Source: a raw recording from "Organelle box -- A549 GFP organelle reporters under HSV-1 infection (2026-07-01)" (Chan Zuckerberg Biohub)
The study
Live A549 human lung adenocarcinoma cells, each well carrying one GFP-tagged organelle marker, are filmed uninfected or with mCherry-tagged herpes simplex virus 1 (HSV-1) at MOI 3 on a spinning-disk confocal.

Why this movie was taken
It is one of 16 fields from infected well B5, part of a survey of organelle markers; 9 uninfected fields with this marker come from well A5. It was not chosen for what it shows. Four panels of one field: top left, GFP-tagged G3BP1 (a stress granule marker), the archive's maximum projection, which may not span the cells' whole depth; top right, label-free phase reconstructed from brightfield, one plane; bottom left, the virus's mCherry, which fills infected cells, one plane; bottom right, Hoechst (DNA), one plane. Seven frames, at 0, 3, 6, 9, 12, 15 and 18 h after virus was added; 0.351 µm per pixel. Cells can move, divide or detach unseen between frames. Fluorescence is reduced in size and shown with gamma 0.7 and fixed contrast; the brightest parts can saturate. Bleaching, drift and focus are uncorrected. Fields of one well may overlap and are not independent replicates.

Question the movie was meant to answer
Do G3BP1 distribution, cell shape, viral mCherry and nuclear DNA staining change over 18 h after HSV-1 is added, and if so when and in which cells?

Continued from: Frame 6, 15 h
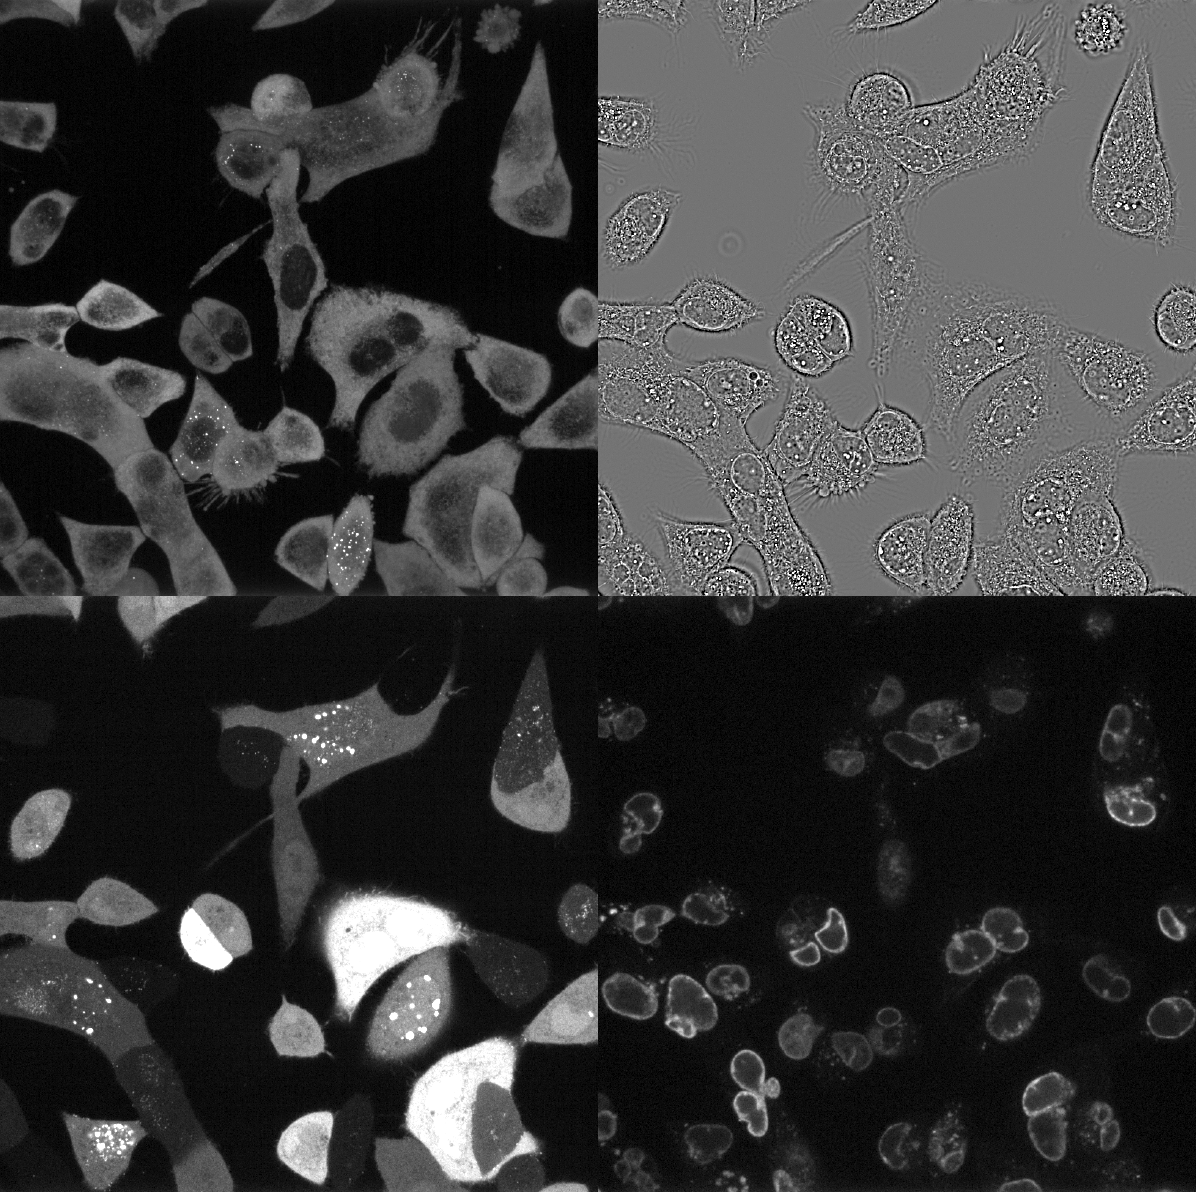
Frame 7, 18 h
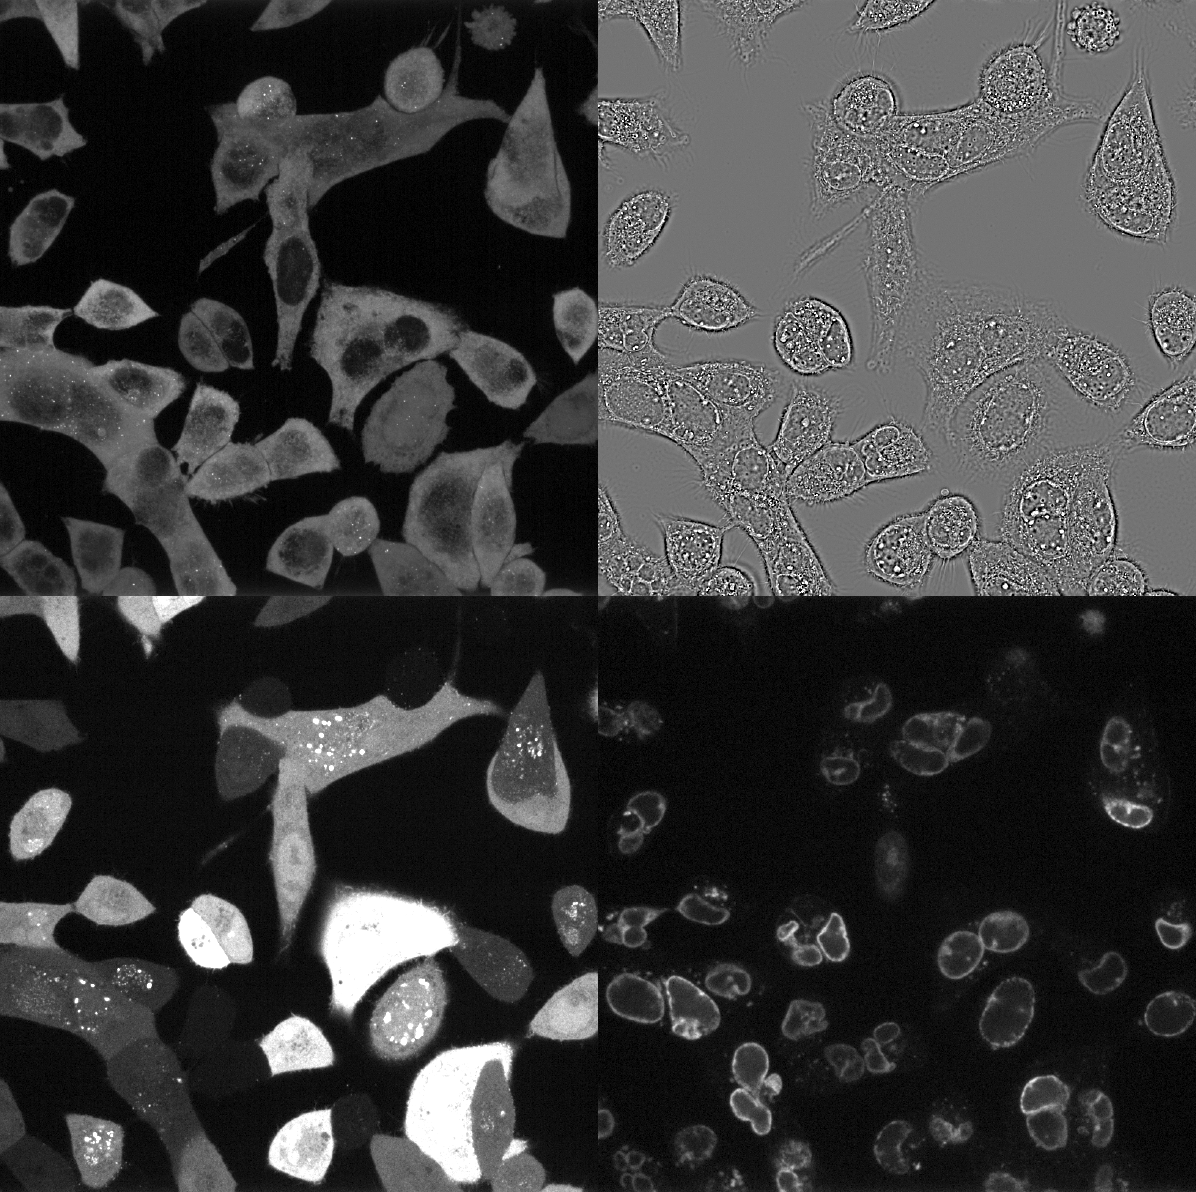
Bright stress granules have mostly dissolved while the infection keeps building. The left-centre cell that still held bright G3BP1 granules at 15 h and the bottom spindle cell have lost nearly all of theirs; upper cells keep a few small ones. The spindle cell has also rounded, so granule loss could reflect viral suppression, translational recovery or declining health. The left-centre pair now shows a trace of mCherry, so if the virus is responsible, it acts when reporter is still low. Conversely, the large left cell, already mCherry-positive, gains small G3BP1 puncta, so viral expression does not exclude all condensation.

The small spiky cell has spread and brightened strongly. The central spindle cell, the crescent cell's neighbour and the upper sheet also brighten, so late-starting cells are still ramping up. DNA rims persist, consistent with ongoing replication.

G3BP1 no longer spares the nucleus in two strongly infected cells: the lower abutting cell, which has pulled away from its partner, and a triangular cell at the right edge. Nuclear G3BP1 rises from about 0.4 of the cytoplasmic level to about equal, while the cytoplasmic signal falls, so a redistribution is likelier than overlying cytoplasm. The DNA rim stays intact and mCherry remains higher in the nucleus, so altered transport is as plausible as a failing barrier. The retained mCherry argues against lysis, and most cells remain attached.

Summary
HSV-1 takes over these A549 cells one by one, while only some mount a visible stress granule response. At 3 h mCherry is at background, but cytosolic G3BP1 has already dimmed and one cell has formed granules. By 6 h, many cells have drawn in, a few show faint mCherry, and a minority condense G3BP1 into granules, probably because translation initiation has stalled. At 9–12 h some cells gain granules and others lose them, while the brightest mCherry cells keep G3BP1 diffuse. This fits other work in which HSV-1 proteins restrain PKR and wild-type virus does not accumulate stress granules [PMC4810271].

Viral expression starts at different times in different cells: strongly in a few by 9 h, and nearly field-wide by 15 h. From 9 h, nuclei increasingly show DNA confined to a rim, sometimes with enlargement, consistent with replication compartments displacing chromatin. By 18 h, most bright granules have dissolved, late-starting cells are still brightening, and most cells remain attached. Secondary spread may contribute late, but staggered onset within the first round could look the same.

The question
Yes, all four features change. Cell shape changes locally at 3 h and broadly at 6 h, with some later respreading. mCherry is first clear at 6 h and nearly field-wide at 15 h. G3BP1 granules start in one cell at 3 h, are prominent at 6–12 h in a minority of cells with little or no mCherry, then mostly disappear by 18 h. Diffuse G3BP1 falls by about 40% over 18 h. DNA rims are suggestive at 6 h, clear in some cells at 9 h, and common at 15–18 h.

Two uninfected fields with this marker stay spread, become denser, show no mCherry rise, rim-confined DNA or comparable bright granule wave, and keep G3BP1 within about 5% of its starting level at 18 h. These changes therefore belong to the infected well, and bleaching alone cannot explain the G3BP1 loss. Hoechst dims in both wells, so its overall fall is only partly informative. One well per condition limits the comparison, and mCherry-negative cells may be infected.

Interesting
1. Granules vanish from several cells around the time mCherry first appears, and before it is clear in some. The central spread cell, probably the later central spindle cell, lost most of its granules by 12 h, with faint mCherry that then rose strongly. An early viral product may dissolve them, or translation may recover or the cell decline. The loss is clear, its cause uncertain. Track single cells more often with an immediate-early reporter, puromycin labelling and eIF2α-phosphorylation staining.

2. G3BP1 enters the nucleus of two strongly infected cells between 15 and 18 h, while mCherry and the DNA rim are retained. Altered nuclear transport or a failing nuclear barrier are possible. Confidence is moderate, because GFP is projected. Confocal stacks with lamin and nuclear-import reporters would test this.

3. The upper mCherry-positive sheet gathers three nuclei that lay apart at 9 h, so fusion is probable, although overlap remains possible. Large mCherry puncta here and in other cells lie mostly within nuclei, without matching G3BP1 granules, so they are probably nuclear clusters of the tagged viral product rather than lysosomes. Membrane labels, mixed-colour cells and capsid-protein staining would help.

